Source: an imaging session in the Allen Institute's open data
# Inhibitory neurons in visual cortex keep reporting a picture that has stopped changing

A striped pattern appears in front of a mouse and then simply stays there. One might expect visual cortex to respond to its arrival and fall quiet, and its inhibitory neurons, known for broad tuning, to say little about which pattern it is. In this mouse they did otherwise. Two thirds of them settled at a level that depended on the pattern, and the population held that arrangement for tens of seconds. It even separated patterns whose stripes ran in the same direction.

The mouse largely stopped working after twenty minutes and spent much of the remaining time motionless. The picture stayed legible in its inhibitory neurons, but the balance among them shifted. A small group of strongly visual cells became less active, and a separate, more superficial group slowly tripled its activity.

## The circuit and the experiment

Inhibitory neurons in the upper layers of primary visual cortex come in several families. Parvalbumin cells restrain the cell bodies of excitatory neurons. Somatostatin cells inhibit their dendrites, and also inhibit other inhibitory cells. VIP cells chiefly inhibit somatostatin cells, and neurogliaform cells, common in layer 1, spread a slow and diffuse inhibition. Most of these families are only weakly selective for orientation, and their subtypes differ in whether they favour rest or arousal (Bugeon et al., 2022, Nature).

Here one female mouse, about five months old, carried the calcium indicator jGCaMP8s in inhibitory neurons of every family. Nothing in this recording marks which family a cell belongs to, so all assignments below are guesses. The account rests on 464 cells, imaged about eleven times a second in seven planes, 400 µm across and 32 to 262 µm deep. Cells visible in two neighbouring planes count once. An eighth plane, nominally at 500 µm, held only a faint copy of the shallowest and is left out. Activity is given as ΔF/F, the fractional rise of a cell's fluorescence above its baseline.

The mouse was at an early stage of learning to report visual changes. In this stage's protocol, a stationary grating stays on the screen and now and then turns by a right angle, with no blank in between. A lick within a second of the change, a hit, earned water, and a premature lick postponed the change. There were 337 changes, a median of 8.5 seconds apart, among four gratings: 0°, 90°, 180° and 270°. Gratings half a turn apart, called twins here, share an orientation and presumably differ only in where their light and dark bars fall.

In the first twenty minutes the mouse caught 60 of 80 changes (75%), where its spontaneous licking would have caught about a quarter. Afterwards it caught 19 of 235 (8%). The other 22 changes came with free water. Neither pupil size nor eye position was available, so arousal can be judged only from licking and from the running wheel.

## A standing grating is held in a standing pattern

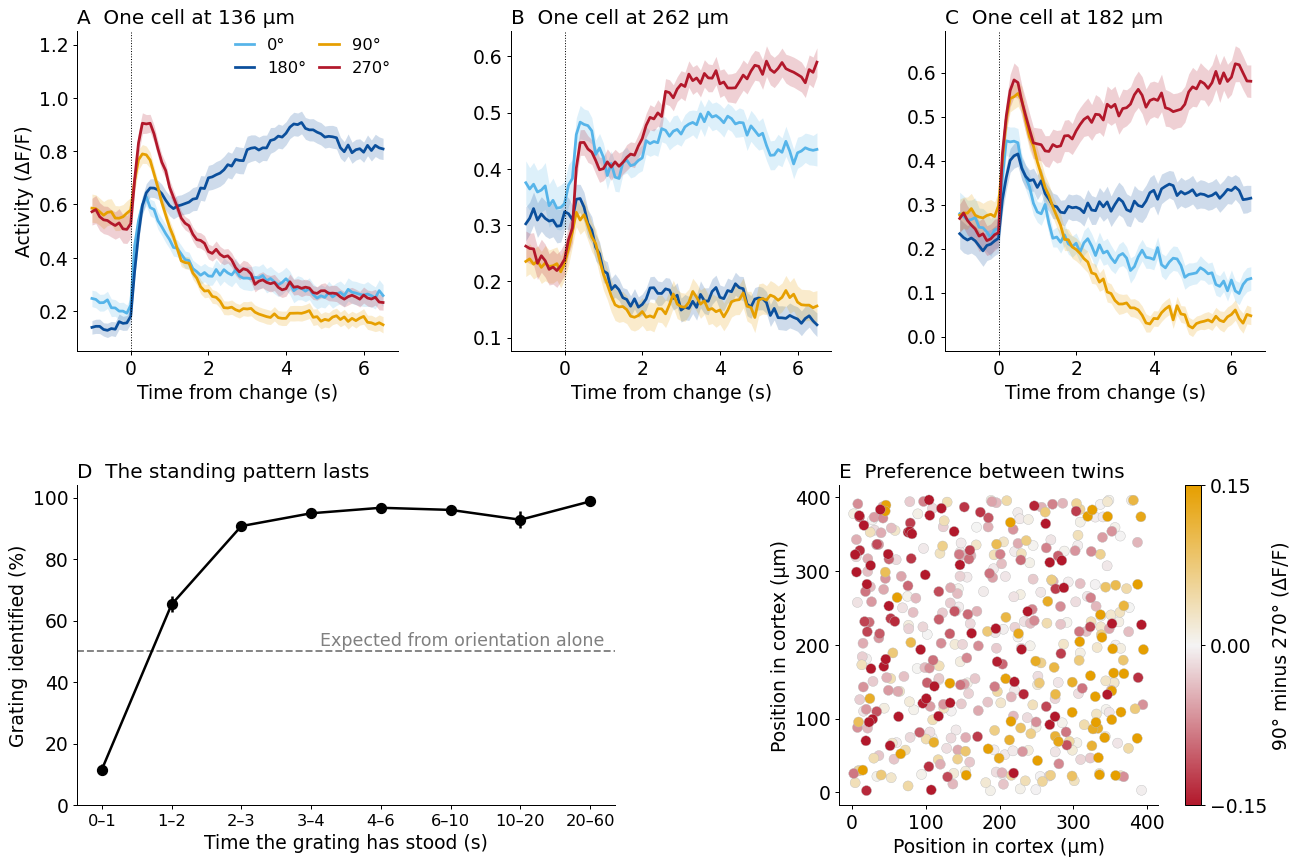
Panels A to C show three of the most selective cells, with shading for the standard error. Each jumps at a change and then moves to a level set by the new grating. The cell in A responds to every change, yet stays on only for 180°. Between 4 and 6.5 seconds after a change, 306 of the 464 cells (66%) still differed among the four gratings. This held for 61% of cells in the two shallowest planes and 76% in the two deepest. Most preferences were slight: in a typical selective cell, the grating explained about 7% of the variation between trials.

Together the cells identified the grating on 97% of trials that had not been used to learn their preferences. Orientation alone would give about 50%, and misaligning the gratings and the activity never gave more than 55%. Fluorescence took two to three seconds to match the settled pattern (panel D), largely because calcium lags. Firing estimated from it already matched the new grating on 60% of trials in the first half second, and the old one on 12%. The pattern then lasted. It identified the grating 93% of the time after 10 to 20 seconds, and 99% of the time after 20 to 60 seconds, in the 18 presentations that stood so long, mostly because the mouse kept licking.

Body movement did not supply this information. Wheel movement identified the grating on only 28% of trials, and the cells were right on all 130 trials in which the mouse neither stirred nor licked. The neuropil, the mesh of fibres around the cells, carried the signal too, but with its glow fully subtracted half of the cells remained selective and the population still scored 96%. Much of the pattern survived a change of state. Preferences learned during rest identified 88% of gratings during work. The reverse gave only 32%, but about 90% after allowing for each cell's average level and range of activity in each state.

The likely source is continuing visual input, since the grating never left the screen. In other work, cortical cells that adapted to a prolonged drifting grating under anaesthesia maintained or increased their activity in awake mice (Keller et al., 2017, eLife). Small eye movements could also keep refreshing the image. What this session adds is that the lasting activity of inhibitory cells is specific to the picture, even when the mouse has stopped responding to it.

## The cells distinguish gratings of the same orientation

Half of the cells, 235 of 464, held different levels for at least one pair of twins. The population told 0° from 180° on 95% of trials, and 90° from 270° on 99%. Twins were as distinct as gratings at right angles: the root-mean-square difference across cells was 0.09 and 0.12 ΔF/F for the two pairs of twins, and 0.09 to 0.12 for the perpendicular pairs. Cells kept their preferences between the first and second half hour (correlations of 0.74 and 0.83).

In fluorescence, the difference between twins doubled from the first second to the fifth. This need not mean that selectivity grows, because calcium accumulates. Estimated firing differed most at the change, then held steady at one half to two thirds of that difference.

Preference had a coarse geography. Cells on one side of the field tended to favour 270°, and cells on the other side 90° (panel E). Position explained only about a tenth of the variation among cells, but about half of the variation in the neuropil, and the slope pointed the same way in six of the seven planes. The cells showed no such slope for 0° against 180°.

A plausible reading is that these neurons report which part of the pattern covers their own patch of visual space: a light bar, a dark bar or an edge. Because cortex maps the visual field, that preference should shift across the tissue. An inhibitory cell that pools nearby excitatory cells of many preferred orientations would lose orientation tuning but could keep this sensitivity to position. Receptive fields were not mapped, so this remains a hypothesis.

## The change itself drives a few cells very hard

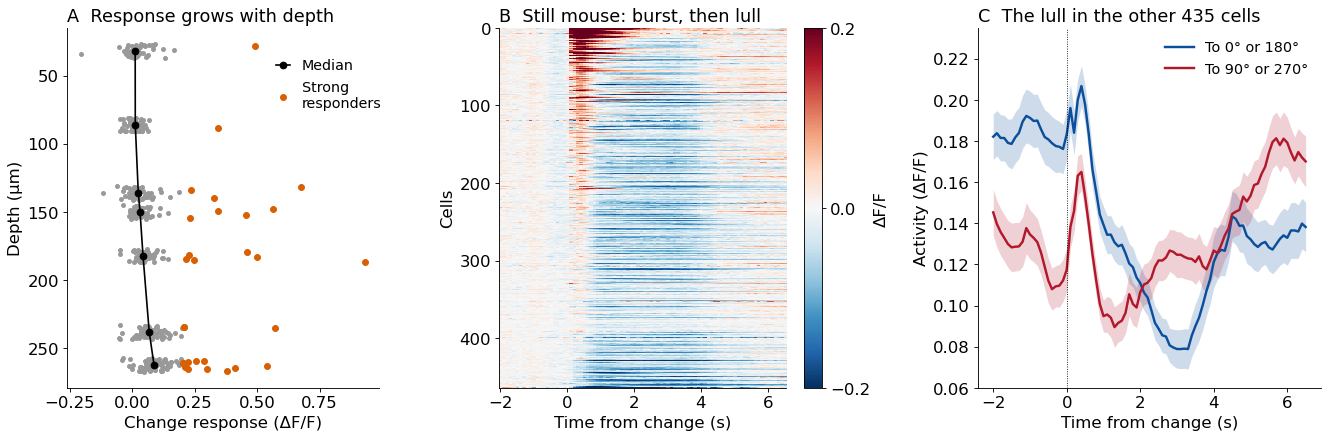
Activity began to rise about 50 milliseconds after a change and peaked at roughly 0.4 seconds. In the first 0.8 seconds, 346 cells (75%) were excited and 41 (9%) were suppressed. Most responses were small, and they grew with depth (panel A). The median was 0.013 ΔF/F in the two shallowest planes and 0.079 in the two deepest. The gradient survived full subtraction of the neuropil. Part of the response came with the mouse's own reaction: when it stayed motionless, just under half of the cells were detectably excited, and the medians were 0.003 and 0.056.

Twenty-nine cells, 6% of the population, formed the upper tail of a continuous range, with responses above 0.2 and a mean of 0.36. They responded as strongly in a still mouse. Only two of these strong responders lay within 100 µm of the surface. All 29 responded to changes in both directions, although 25 then settled at levels that depended on the grating. The same cell can therefore signal first that something changed, and then what is there.

Their burst did not wear out. It averaged 0.35, 0.36 and 0.37 in the three thirds of the hour, while the hit rate fell from 75% to 2%. The mouse's failures were not caused by the change failing to reach this part of cortex.

These may be somatostatin cells. That family responds to high-contrast drifting gratings of all directions (Millman et al., 2020, eLife), and locomotion increases its responses to large stimuli (Dipoppa et al., 2018, Neuron). Here 22 of the 29 were more active during walking, but so were most other cells, and walking raised their standing level without enlarging their burst. Parvalbumin cells remain a possibility.

## In a still mouse, the burst is followed by a lull

When the mouse stayed motionless through a change, the longer-lasting effect on most inhibitory cells was a decrease (panels B and C). From one to four seconds afterwards, 326 cells (70%) were below their earlier level. Only about 20 were above it, most of them strong responders. The 435 cells outside that group fell by 0.046 ± 0.007 ΔF/F on average and had recovered by about five seconds. Equally still periods at unrelated times gave a fall of only 0.003. The 18 still trials with a scheduled but withheld change gave 0.01, though they were too few to differ reliably from real changes.

The two directions of change contributed unequally, because standing activity was higher under 90° and 270°. After a turn to 0° or 180°, activity fell by 0.08 and 81% of cells were below their earlier level. After a turn the other way, it fell by only 0.015, and 26% were below. Yet the lull was more than a step between two levels, because activity undershot the new grating's own later level in both cases. The trough came at 1.3 seconds after a turn to 90° or 270°, and at 3.1 seconds after a turn to 0° or 180°.

The strong responders might silence the rest directly, but there was little sign of it. Larger bursts went with shallower lulls (correlation 0.29), and no reliable opposite relation emerged once orientation and shared fluctuations were allowed for. A lull lasting seconds may instead reflect a withdrawal of excitation, as the new image interrupts the ongoing activity of resting cortex. Excitatory cells were not recorded, so this is untested.

## The previous grating leaves a fading trace

Each grating could be preceded by either of two twins, which allows the past to be separated from the present. Between 4 and 6.5 seconds after a change, the cells still revealed which twin had come before on 73% of trials for one pair and 88% for the other. Misaligned comparisons reached at most 61%. The trace was a weak continuation of the old pattern, with no sign of a reversed afterimage. For 90° against 270°, it fell to about half within one second and to a tenth by four. Estimated firing retained part of it (67% and 77%), but slow clearance of calcium could still be the cause, so it should not be taken as evidence of a memory.

Other effects of history were modest. Strong responders jumped by 0.41 when the old grating had stood for more than 15 seconds, against 0.34 when it had stood for less than eight. They reached the same level in both cases, 0.56, and had simply started lower after the long wait. This suggests mild adaptation of their standing activity, with the response to a new image left intact. A hit on the previous change made no detectable difference to their next burst.

## A superficial group rises during rest

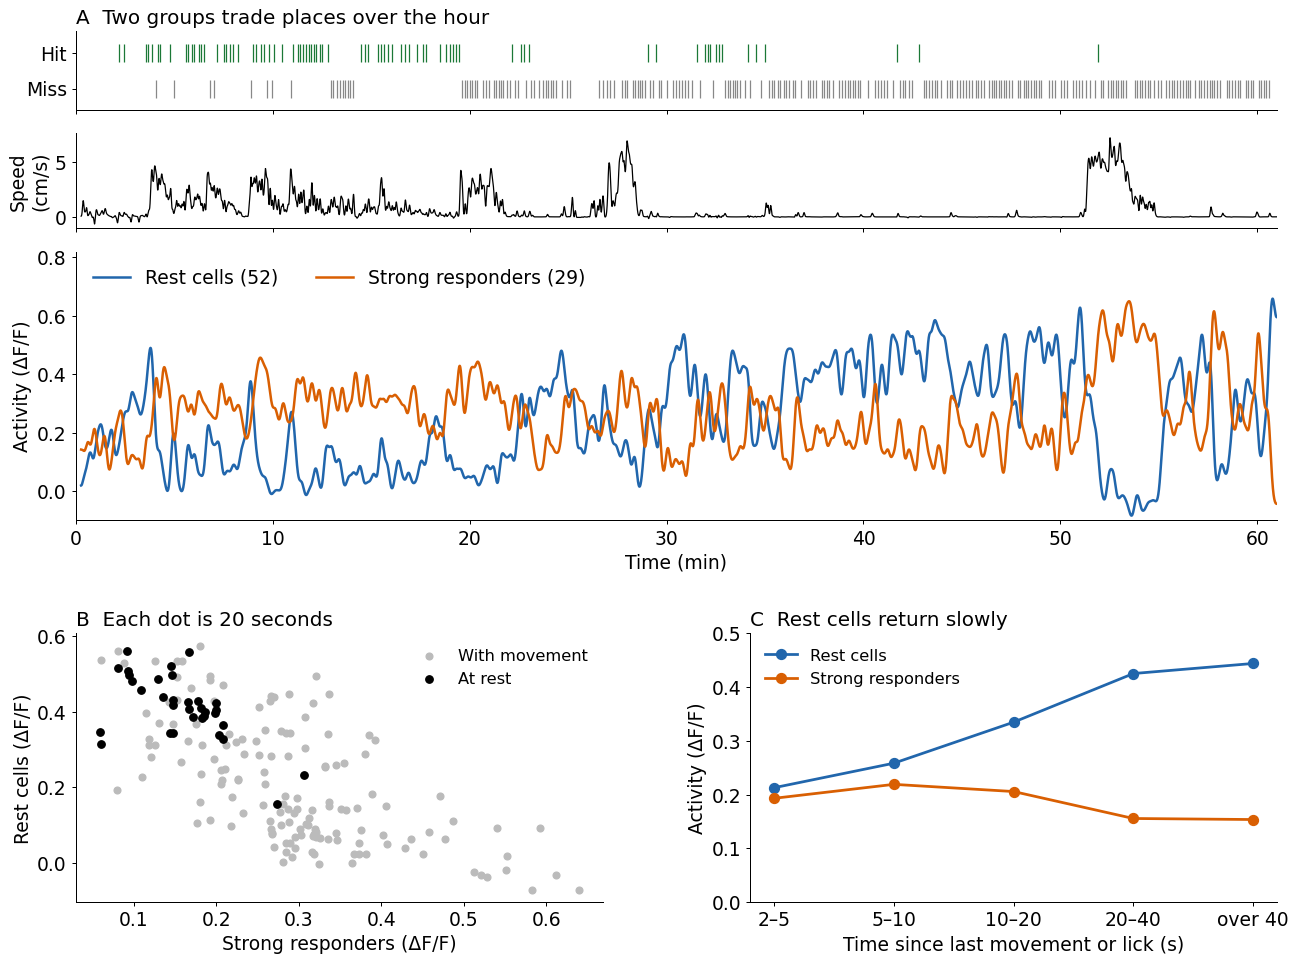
Walking, though slow at about 4 cm/s, raised the activity of 275 cells (59%) by more than 0.05 ΔF/F, both in the first forty minutes and in the last twenty. By the same standard, 52 cells (11%) did the opposite. These rest cells averaged 0.38 during sustained stillness, 0.13 during walking and 0.12 during the twenty minutes of work. They made up 15% of cells above 200 µm and only 3% below. Their exact number depends on the threshold, but the preference was repeatable: of 64 cells that favoured rest in the first forty minutes, 55 did so again later.

Rest cells and strong responders behaved like the two ends of a seesaw (panels A and B). Over 20-second stretches their activity had a correlation of −0.71, and it was still −0.59 among stretches spent at rest. Slow drift of the recording cannot explain this, because a late bout of walking, near minute 52, reversed the two groups for several minutes before they swapped back.

Rest cells returned slowly after a movement, while the strong responders declined only slightly (panel C, all pauses). Within the 24 long pauses, rest cells averaged 0.27 between two and ten seconds and 0.43 between 20 and 40 seconds, rising in 23 of them. Movement as such did not shut them down. They rose briefly with licks, and from second to second they fluctuated together with the cells that favoured walking (correlation 0.77). They seem to share fast input with their neighbours while following a slower state of their own, perhaps the ebbing of arousal. Long rests came only after the mouse gave up, so satiety may also contribute.

Two mechanisms are plausible. Somatostatin and VIP cells inhibit each other, and high-contrast gratings suppress many VIP cells (Millman et al., 2020). Arousal might strengthen the strong responders' drive from the ever-present grating, so that they hold the rest cells down. When the task ended, the strong responders did fall to baseline and the rest cells climbed to 0.64. But the remaining cells rose too, from 0.10 to 0.37, the event coincided with a movement, and the rest cells had been quiet before the task began. Alternatively, neuromodulators may push the two groups in opposite directions independently. Most VIP cells favour running, but a superficial VIP type and some neurogliaform cells favour rest, as do parvalbumin basket cells (Bugeon et al., 2022). Depth makes the first two the likelier candidates.

## A hit adds a surge that also comes with unrewarded licks

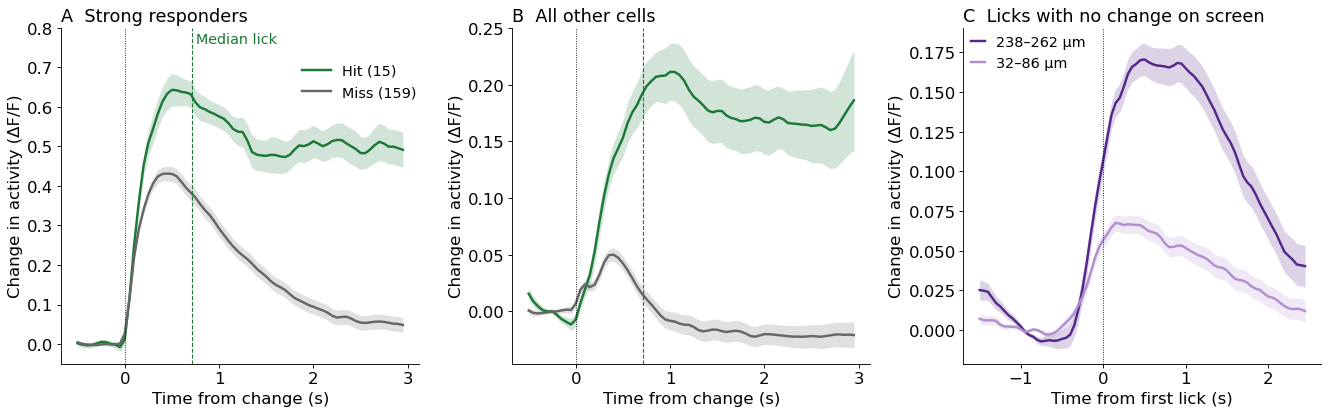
After giving up steady work, the mouse occasionally roused itself. From stillness it answered 15 changes and missed 159 (panels A and B). For the first 0.2 seconds the two outcomes were hard to tell apart: strong responders rose by 0.24 on hits and 0.21 on misses, and the other cells by 0.02 on both. Then they diverged. Between 0.4 and 0.8 seconds the other cells had risen by 0.17 on hits and only 0.03 on misses, and on hits the lull never came. The divergence was clear by 0.2 to 0.4 seconds, ahead of the median lick at 0.71 seconds, but just as the wheel was starting to stir. Misses on which the wheel moved also brought a rise, of 0.12.

This could be mistaken for a signal of detection or reward, but much the same surge occurred without either. At 148 spontaneous bouts of licking, with no change and no water, 432 cells (93%) became more active, and the population rose by 0.11 (panel C). The rise began about 0.3 seconds before the first lick, at nearly the same moment as a small twitch of the wheel. Free water pointed the same way. Ten drops that stirred a still mouse were followed by a rise of 0.25, while three that it ignored were followed by an average of 0.01.

The surge therefore probably reflects arousal and the start of movement, conveyed by motor or neuromodulatory input. Reward is known to recruit VIP cells across cortex in ways that arousal does not fully explain (Szadai et al., 2022, eLife). Such a signal could be hidden here, since drinking and moving nearly always came together.

## What this suggests about the circuit

In this one mouse, the same inhibitory population carried signals on very different time scales. A change produced a burst lasting about a second, followed by a lull or, if the mouse acted, a surge. The picture set a pattern that lasted as long as it could be followed. Which cells were most active shifted with behavioural state, over tens of seconds. One session cannot show whether training shaped any of this. It does suggest that an unchanging scene is no neutral baseline for cortex: each new image arrives in a circuit whose inhibitory cells are already patterned by the last one, and by how long ago the animal moved.

